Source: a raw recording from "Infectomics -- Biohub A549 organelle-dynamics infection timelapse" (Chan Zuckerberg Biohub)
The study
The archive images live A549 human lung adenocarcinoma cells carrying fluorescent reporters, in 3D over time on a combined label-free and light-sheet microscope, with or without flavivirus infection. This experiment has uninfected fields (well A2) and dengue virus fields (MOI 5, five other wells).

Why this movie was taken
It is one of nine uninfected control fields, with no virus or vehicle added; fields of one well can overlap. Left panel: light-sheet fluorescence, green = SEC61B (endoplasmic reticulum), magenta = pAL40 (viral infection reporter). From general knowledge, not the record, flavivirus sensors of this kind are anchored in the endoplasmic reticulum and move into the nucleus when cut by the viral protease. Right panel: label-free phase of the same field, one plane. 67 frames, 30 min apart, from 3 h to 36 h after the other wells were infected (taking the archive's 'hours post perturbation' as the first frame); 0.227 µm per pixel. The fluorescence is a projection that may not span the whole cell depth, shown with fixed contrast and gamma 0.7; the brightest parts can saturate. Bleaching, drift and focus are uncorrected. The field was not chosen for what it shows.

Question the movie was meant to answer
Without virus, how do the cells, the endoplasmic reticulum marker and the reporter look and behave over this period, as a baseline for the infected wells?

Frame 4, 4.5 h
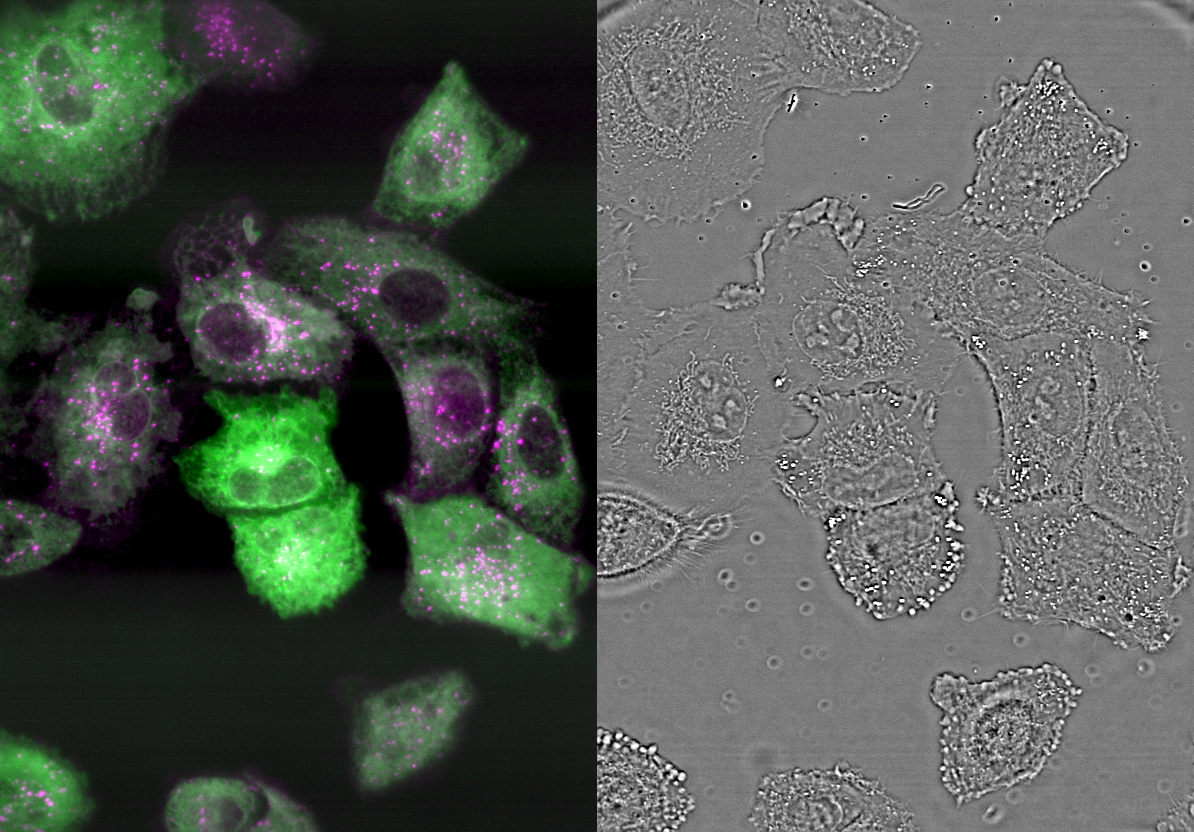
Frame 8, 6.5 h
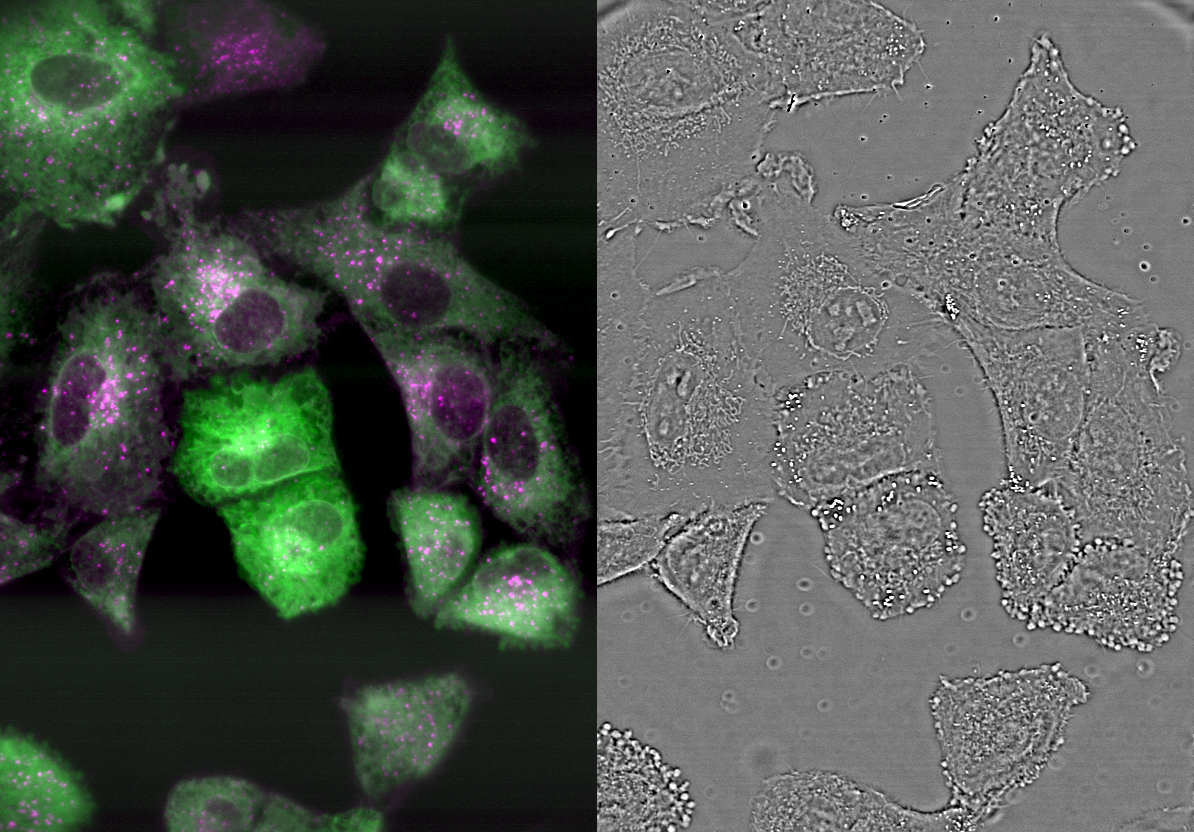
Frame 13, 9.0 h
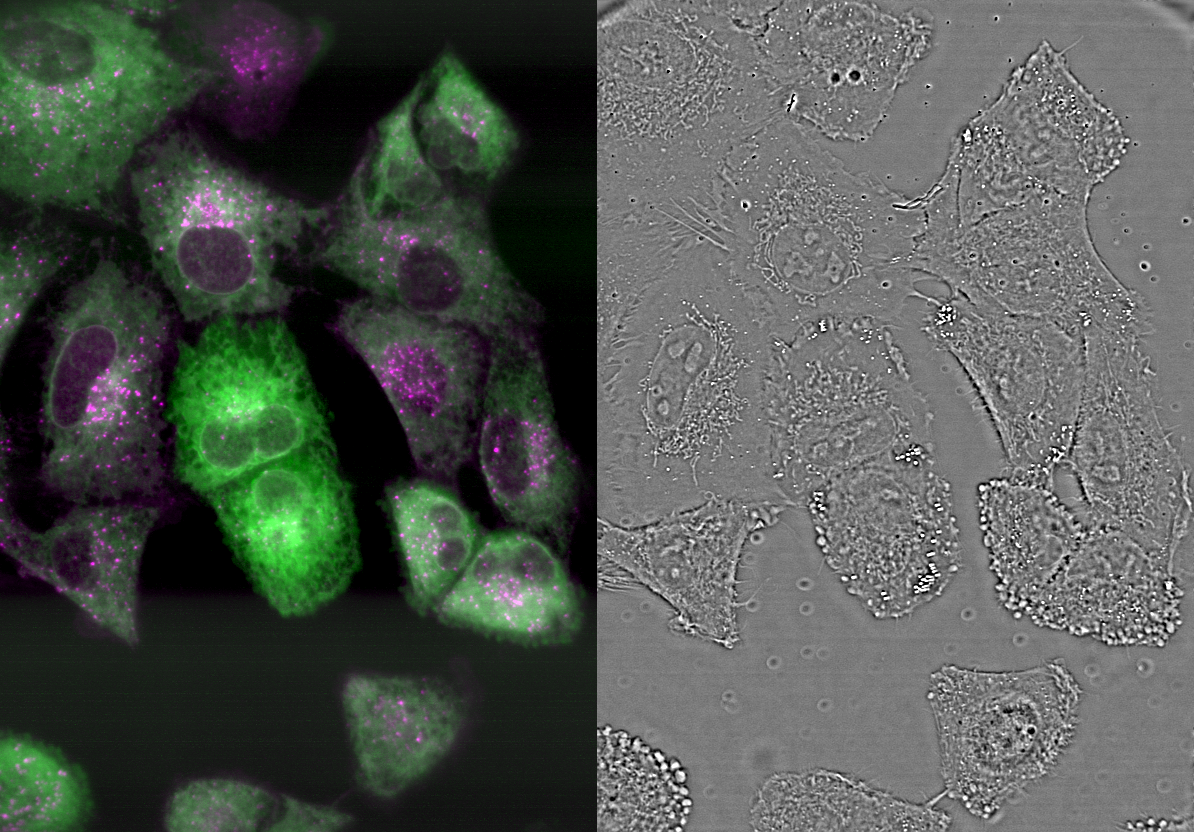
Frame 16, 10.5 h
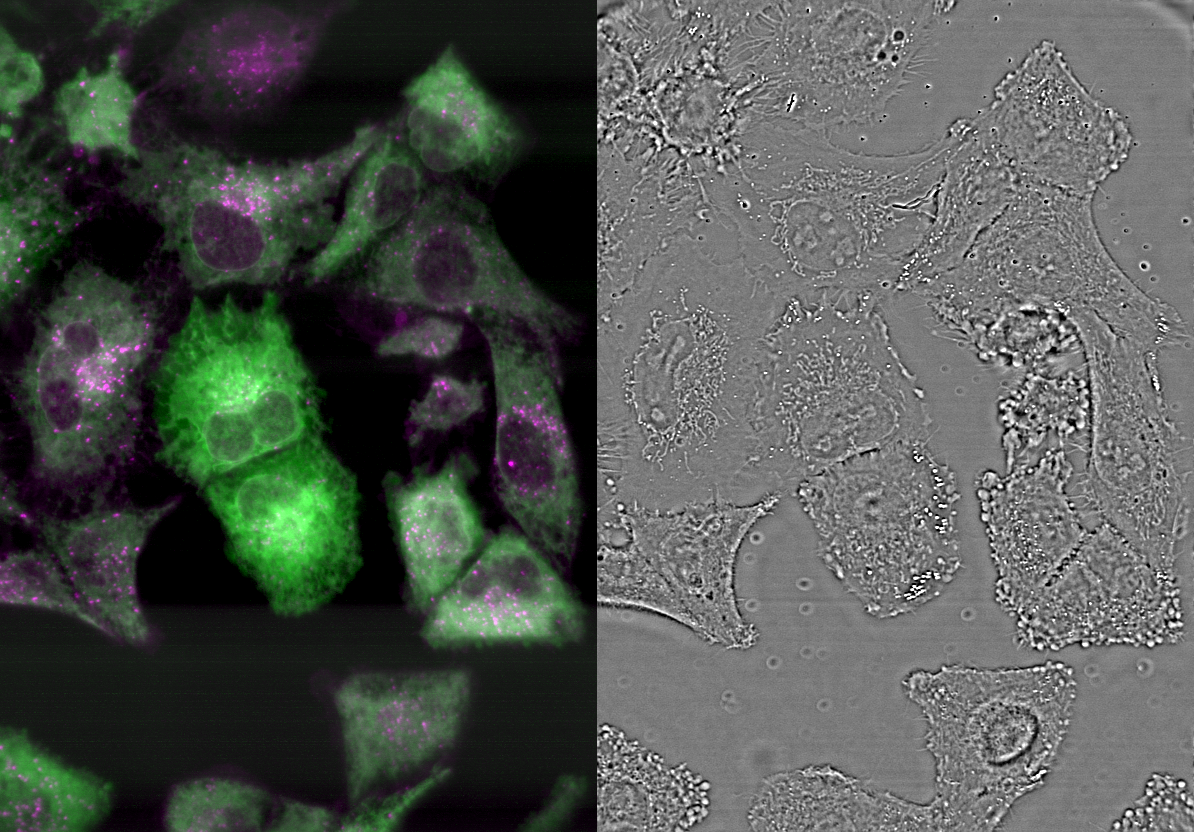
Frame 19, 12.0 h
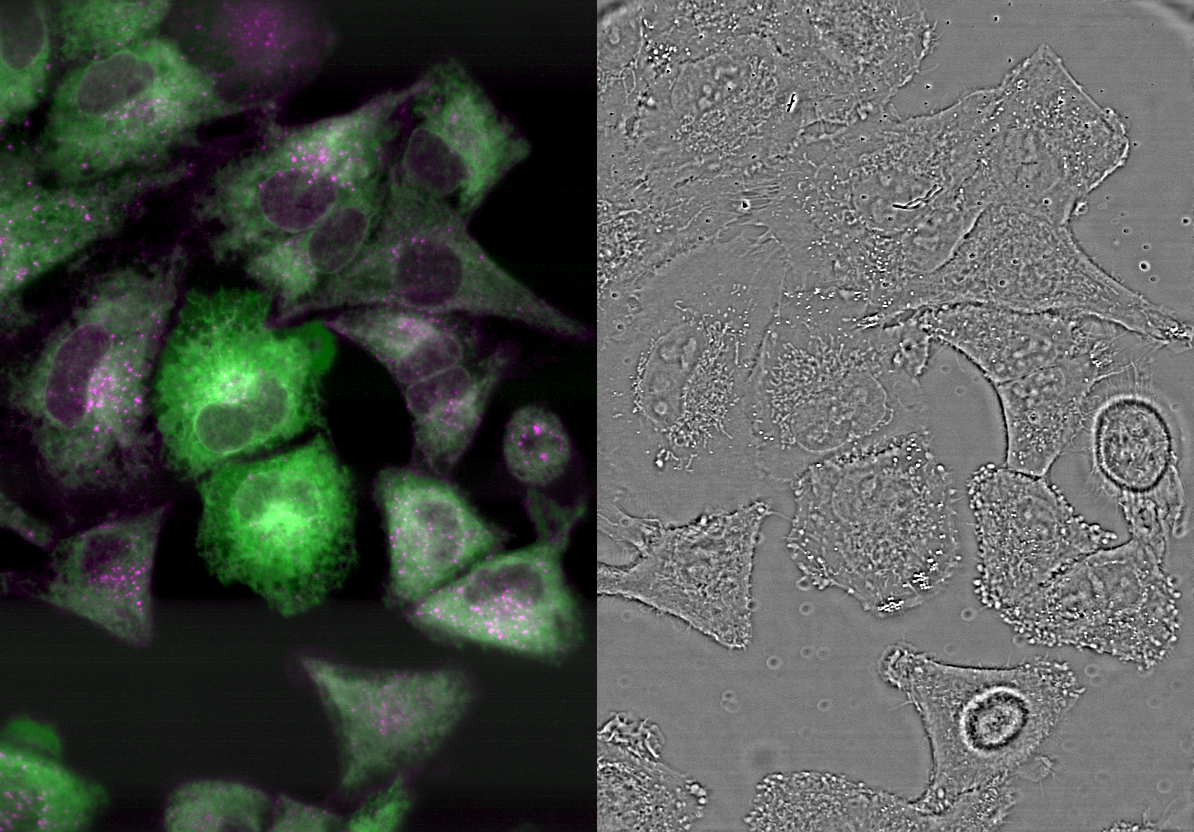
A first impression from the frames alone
PAL40 extends into thin cell margins where SEC61B is scarcely visible. Seen: a faint pAL40 veil projects beyond the SEC61B edge of the newborn daughter at 3.5 h. Similar pAL40-only margins surround many cells throughout, while the central cell-free gap stays dark, so it is not simply uniform background. The first note raised this only for retraction fibres. Inference: part of the sensor signal may be cytosolic or at the plasma membrane rather than ER-anchored, consistent with a diffusible pool supplying the nuclear haze. Unequal display contrast, gamma and scattered light could exaggerate it.

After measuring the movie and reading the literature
Infection sensor reaches beyond the ER marker
In sparse cultures, a small part of an infection sensor assumed to sit in the endoplasmic reticulum also appears in thin cell edges where a marker of that reticulum is almost absent, but whether it lies in the surface membrane or floats in the cell fluid is not settled.

What decides the question cannot be done here: there is no membrane dye, optical section, FRAP or digitonin test, and my one rim test went against a plasma-membrane pool (no pAL40 rim at 3 of 3 stretches of one dividing cell). So the compartment is unresolved.

The sensor pAL40 is expected to mark the endoplasmic reticulum. The first reader saw it in thin margins without SEC61B. In sparse early frames this is real. Beside a newborn daughter at 3.5 h a phase-visible ruffle holds sensor at 42-69 units and ends sharply, while SEC61B does not change. In 60 of 60 frames from the first six hours of five movies, margins show more sensor excess than SEC61B excess; with distance matched, the excess is 2.8-6.5 against 0.2-2.0 in 5 of 5 movies, and ten shifted-phase nulls give -3.6 to +1.3. These are field averages of consecutive frames from effectively three wells, not counts of cells. One lamella of a cell without sensor reads as empty ground (33.5 against 32-33).

Could processing produce it? The movies are projections with a black cut-off. I undid the gamma and used rows where SEC61B is not clipped, and SEC61B is brighter in the body, so glare would favour it. Projection can exaggerate folded ruffles, and clipping certainly exaggerates purely magenta edges in dark bands, including round the left-hand cells and fibres. Some margins do contain SEC61B: two bottom-cell profiles rise by about 10, a frame-4 lamella is reticular, and late confluent margins gain SEC61B. The claim is therefore limited to early, sparse cells.

Infection does not settle it. Margin sensor falls about 70% in 2 of 2 dengue fields and in 0 of 3 uninfected fields, which share one well. But its ratio to cytoplasmic sensor is roughly unchanged, so this shows only that the margin follows total unconverted sensor.

My leaning is ordinary leakage to the surface membrane (about 45%), from ruffle rims and fibres and from known leakage of tagged membrane proteins (PMC12393879). Cytosolic sensor is close behind (about 35%): nuclear haze exceeds SEC61B. Against it, uninfected nuclei remain dimmer than cytoplasm, but pAL40's design is not given. Sparse ER (12%) and artefact (8%) remain. The link proposed between margin veil and nuclear haze is untested.

No paper accompanies the data. The closest sensor paper opened, FlavER (PMC9640912), describes ER colocalisation and, in the parts read, no edge signal. What is new is only this measurement: a caveat that non-nuclear pAL40 is not wholly ER-marker-positive.

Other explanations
1. Cytosolic or uninserted sensor, about 35%. For: nuclear/cytoplasmic ratio 0.39-0.59 for pAL40 against 0.12-0.31 for SEC61B (group means in 7 movie-frames, 43 nuclei in all, not unique cells); no cortical rim. Against: a released nuclear-targeted fragment should fill nuclei, as after infection, yet uninfected nuclei stay dimmer than cytoplasm (assumes the sensor carries a nuclear signal). The metaphase hole is about 22 against about 160 in the body (1 cell), but its pixels were selected as dark and chromosomes exclude soluble protein.
2. Peripheral ER carrying pAL40 with little visible SEC61B, about 12%. For: reticular lamella in frame 4, faint SEC61B in some margins, margin proportional to cytoplasmic sensor. Against: SEC61B is flat across the continuous daughter lobe.
3. Artefact as the whole cause (glare, projection, wavelength-dependent blur, clipping), about 8%. Against: unclipped rows, shifted nulls, brighter SEC61B body, and a lobe that ends abruptly 6-12 um out.

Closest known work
Nearest on the sensor: PMC9640912 (opened in part), FlavER, a dengue sensor with a transferrin-receptor transmembrane anchor and KDEL that moves to nuclei on infection. Same: tethered nuclear-translocation sensor. Differs: described as colocalised with the ER; no edge signal mentioned in the parts read.
Nearest on the mechanism: PMC12393879 (passages), tagged emerin and isolated transmembrane segments travel to plasma membrane or lysosome. Same kind of leakage; different protein, no infection sensor.
Also opened as passages: PMC12336820 (later FlavER), PMC5850402 (Zika NS4B-NLS-GFP in A549, colocalised with TRAP-alpha), PMC11203561 (PLpro sensor, Pearson 0.93 with an ER marker). None of the passages mentions margins; figures were not available.
What is left as new: only the measurement that pAL40 in this dataset has such a margin signal.

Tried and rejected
- First shell analysis used means and gave a bright-nucleus spike (39.9, B4 frame 20); in it the main movie also had three negative near-edge shells (1-3 um: -4.4 at frame 12; -6.7 and -1.6 at frame 20). Replaced by medians at 2-6 um excluding bright pAL40.
- Cortical rim on the frame-50 dividing cell: plateau, no peak. The rising pAL40/SEC61B ratio at its edge (2.23 outermost against 1.2 inside) is confounded by SEC61B clipping and ER leaving the cortex.
- Fibre test, frame 33: weak. SEC61B also correlates with phase (0.21 against 0.35) and mean levels are close (14.6 against 12.6). The control box was contaminated by a neighbour and is not used.
- A B4 pAL40-free body box lay partly on another cell (94, SD 63); two B4 nuclei (10, 14) had no local ground measured.
- An earlier reading that infection specifically removes the margin pool is withdrawn: margin/cytoplasm ratio did not fall consistently.

